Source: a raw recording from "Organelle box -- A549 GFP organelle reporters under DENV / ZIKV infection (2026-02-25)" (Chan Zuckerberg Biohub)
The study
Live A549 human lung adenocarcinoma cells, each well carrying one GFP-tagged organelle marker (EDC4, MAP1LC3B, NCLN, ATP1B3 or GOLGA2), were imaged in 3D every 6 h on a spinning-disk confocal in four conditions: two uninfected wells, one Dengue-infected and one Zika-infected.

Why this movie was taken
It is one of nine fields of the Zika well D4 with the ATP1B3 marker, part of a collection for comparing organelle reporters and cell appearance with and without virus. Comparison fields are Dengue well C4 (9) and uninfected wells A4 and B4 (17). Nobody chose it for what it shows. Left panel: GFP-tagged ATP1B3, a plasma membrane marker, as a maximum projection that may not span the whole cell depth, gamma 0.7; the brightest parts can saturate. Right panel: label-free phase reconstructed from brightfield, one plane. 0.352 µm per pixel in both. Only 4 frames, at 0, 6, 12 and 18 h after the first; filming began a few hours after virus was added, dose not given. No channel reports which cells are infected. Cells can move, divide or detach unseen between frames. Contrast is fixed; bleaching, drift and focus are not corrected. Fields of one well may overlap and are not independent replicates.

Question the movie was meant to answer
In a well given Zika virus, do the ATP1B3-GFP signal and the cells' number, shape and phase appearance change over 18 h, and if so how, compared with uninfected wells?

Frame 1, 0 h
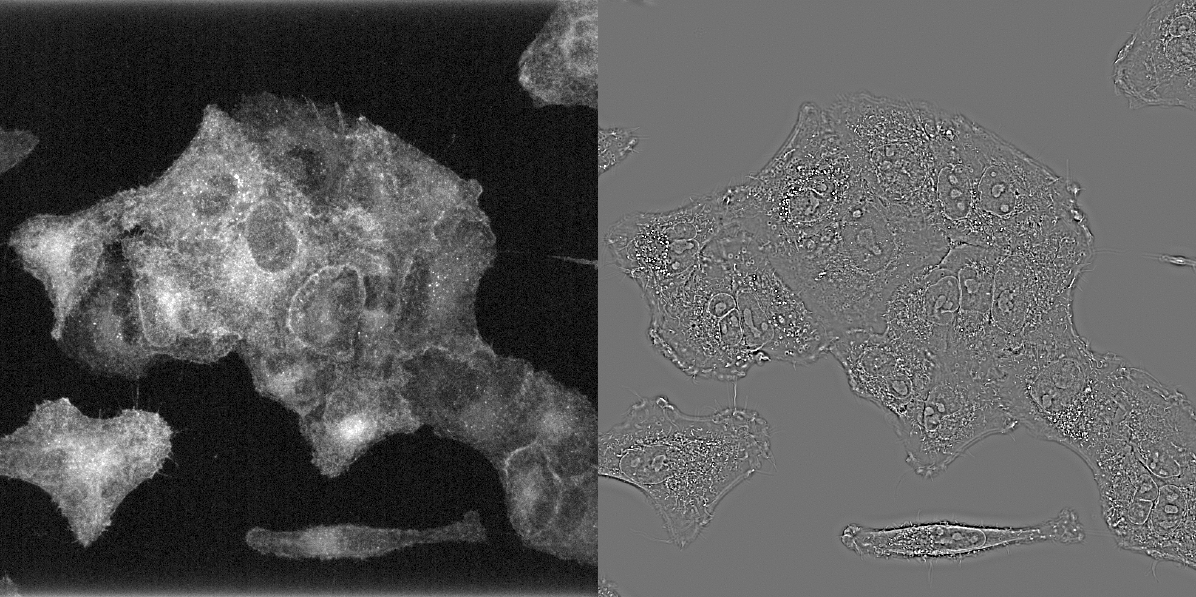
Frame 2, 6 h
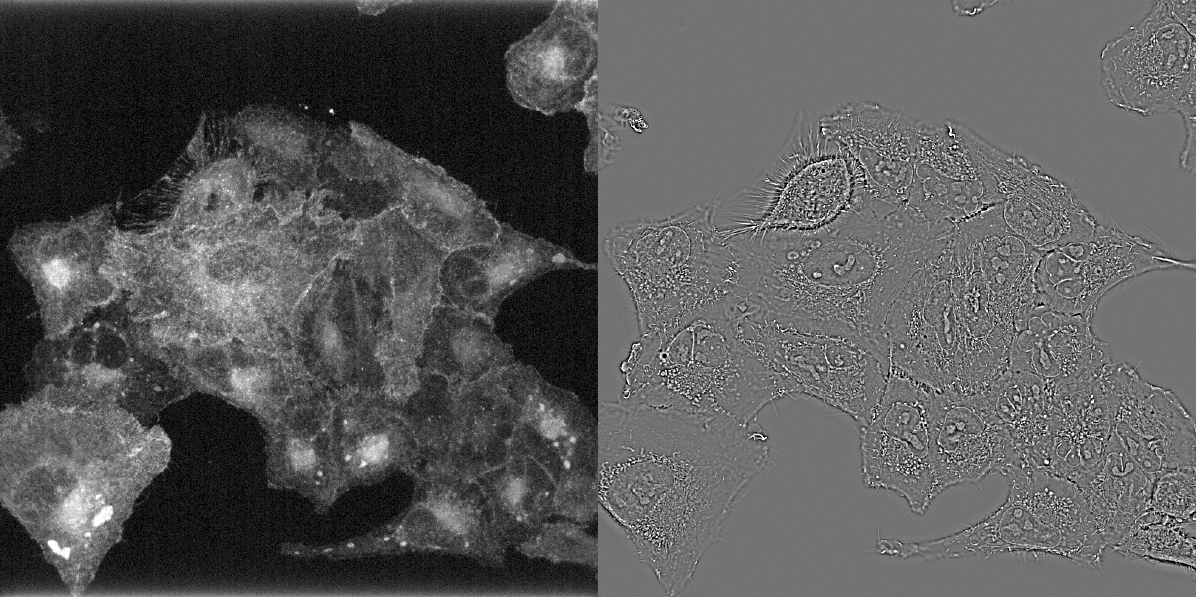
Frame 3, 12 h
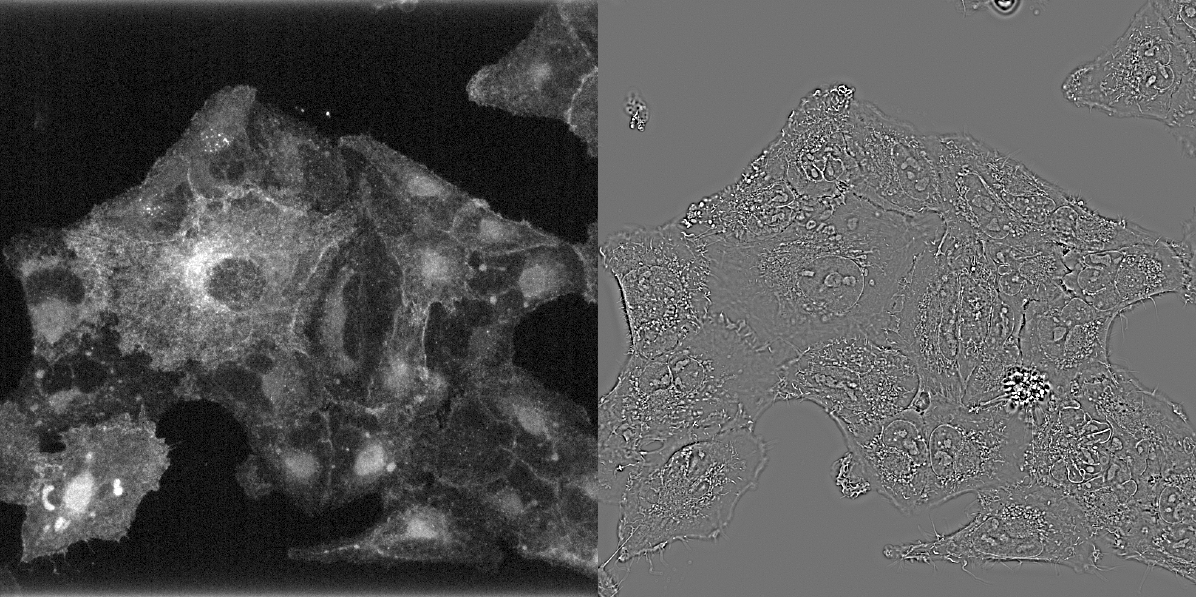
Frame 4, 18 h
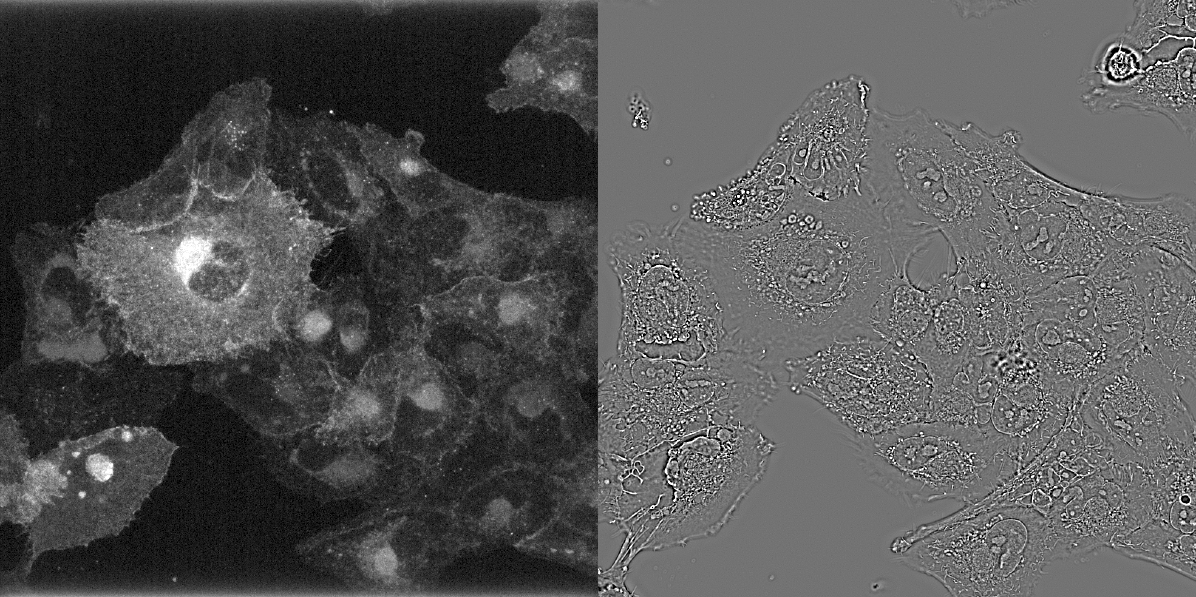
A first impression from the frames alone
Cells lose surface ATP1B3 progressively while juxtanuclear pools appear or persist. Frames show broad, granular surface label at 0 h giving way to dim surfaces with compact masses beside nuclei from 6 h onward. My earlier measurements put the fall at about 20, 40 and 60% over typical cell area, while uninfected fields brightened, so common bleaching does not explain it. Established knowledge: the β subunit must assemble with α to leave the ER, and flaviviruses remodel the ER and repress translation. Inference: blocked export, reduced synthesis or faster endocytosis could each lower surface pump, with possible costs to ion balance and adhesion. A Dengue field also dimmed, so the response may be shared by flaviviruses or reflect general stress. Infected cells are unmarked and this is one well.

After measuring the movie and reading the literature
Zika-well cells lose surface sodium-pump label
Over 18 hours in a well given Zika virus, much of the cell layer lost about half of a fluorescent sodium-pump subunit while some cells showed compact fluorescent clumps beside their nuclei, and cells in two uninfected wells kept their label.

No channel marks infection or the ER, and there is one well per virus, so the cause of what follows is untested.

ATP1B3 is the beta3 subunit of the sodium-potassium pump and normally lies at the plasma membrane. In this Zika-well field the tagged protein covers most cells at 0 h and is dim over most of the island by 18 h. The median over cell area falls 226, 177, 141, 99, whatever threshold defines the cells, and also at thin free edges, 134 to 64. In cell-sized tiles, 82 of 138 in three Zika fields end below half of their field's starting median, as do 19 of 45 in one Dengue field, but only 3 of 113 in fields from two uninfected wells. The fall is not universal: one large central cell keeps most of its label.

Shared bleaching does not explain this, since uninfected fields end where they began. An optical change in one well is less likely but not excluded: two debris specks also dimmed, and the projection may miss part of the cell depth. Spreading contributes: in Zika field 8, mean signal times cover did not fall.

The pools need a narrower claim. About 13 of 25 cells in the main field show a compact mass at 18 h by eye, and small bright bodies rise at 6 h in all three Zika fields. But large masses counted by absolute contrast neither increase nor exceed uninfected fields clearly, and the brightest peaks dim. The pools are better described as spared while the surface fades than as the place where surface pump goes.

The order of small bodies first and juxtanuclear masses later resembles ER clusters converging into the main replication compartment in Zika (PMC10754076), seen on one side of the nucleus in A549 (PMC13288479). Flaviviruses also repress host translation (PMC5225315). I infer that supply of new subunit falls while the surface pool turns over. Export block may add to it, but mass brightness does not show it; endocytosis and general stress remain open.

The record reports no result, and I found no paper on ATP1B3 in this setting. What is new is the loss of this pump label, shown for fields of one Zika and one Dengue well. Deciding test: surface and total ATP1B3 with an ER marker and viral NS3 in the same cells, in replicate wells with inactivated virus.

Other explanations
1) Bleaching, illumination or focus. Against: uninfected fields hold level on the same schedule; empty background is steady at grey 19-22 in main, although that only tests camera offset; one cell stays bright; phase texture changes from 0 h to later in all wells. For: the only two static debris specks usable also dim from 6 to 18 h (11844 to 7588, saturated; 3798 to 2098, a fall similar to the cells'); other fields had no usable speck. A well-specific optical change is not excluded: 0.1.
2) Projection: it may not span the cells, so surface moving out of the range would look like loss. Dimming at thin edges speaks against it, but cannot settle it: included in 1.
3) Spreading, thinning or crowding. Against: field-summed GFP falls in main, Z3 and D3; Zika field 8 reaches cover 0.92 and still dims 169 to 90. For: in field 8 mean times cover rises 108 to 122 (computed), so its label per field is not lost; cells may also enter. Contribution likely; sole cause 0.1.
4) Faster endocytosis into juxtanuclear endosomes: 0.2; absolute pool brightness does not rise, which is mildly against.
5) Stress, inoculum or interferon response without replication, or a well effect before virus: 0.15.
6) Masses are Golgi, GFP-driven ER whorls, endosomes or aggresomes: together 0.4. Uninfected cells have mainly diffuse juxtanuclear label, but absolute counts overlap.

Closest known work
Nearest: PMC10754076 (opened). Live ER marker shows Zika ER clusters merging into perinuclear main replication compartments; perinuclear compartments also in Dengue. Same: small bodies first, juxtanuclear masses later. Differs: ER marker, HeLa time-lapse, no plasma-membrane protein in the passages read. Left as new: loss of surface sodium-pump beta3 label in living A549.
PMC13288479 (opened): Zika and West Nile replication vesicles cluster on one side of the nucleus in A549 with modified ER. No pump in the passages read.
PMC5225315 (opened): DENV and ZIKV repress host translation; no ATP1B3 in the passages read.
PMC10698153 (opened): proteome of Zika-remodelled ER; no relevant match for ATP1, sodium or plasma membrane in the text; supplementary tables not seen.
PMC7363852 (opened; abstract): pump inhibitors block Zika replication; my search words found nothing on pump level or location in infection.
PMC7708840 and PMC9640912 (not opened; abstracts): dense ER matrices in Zika; live ER reporter in Dengue.

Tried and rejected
Large-mass number by absolute contrast: no rise and no separation from uninfected. Large-mass count by local threshold: noisy. Edge sharpness of masses: Zika 0.075-0.10, uninfected 0.056-0.094, overlapping. Debris as an intensity standard: both specks dim and the larger saturates. Speck test in other fields: none usable. Claim that peripheral bodies merge into single masses: cannot be tracked at 6 h spacing, so reduced to an order of appearance. Cells were not tracked or segmented one by one; only the central cell was followed by hand. A folder other10 was present in the sandbox without my opening it and was not used. The last two searches were refused.

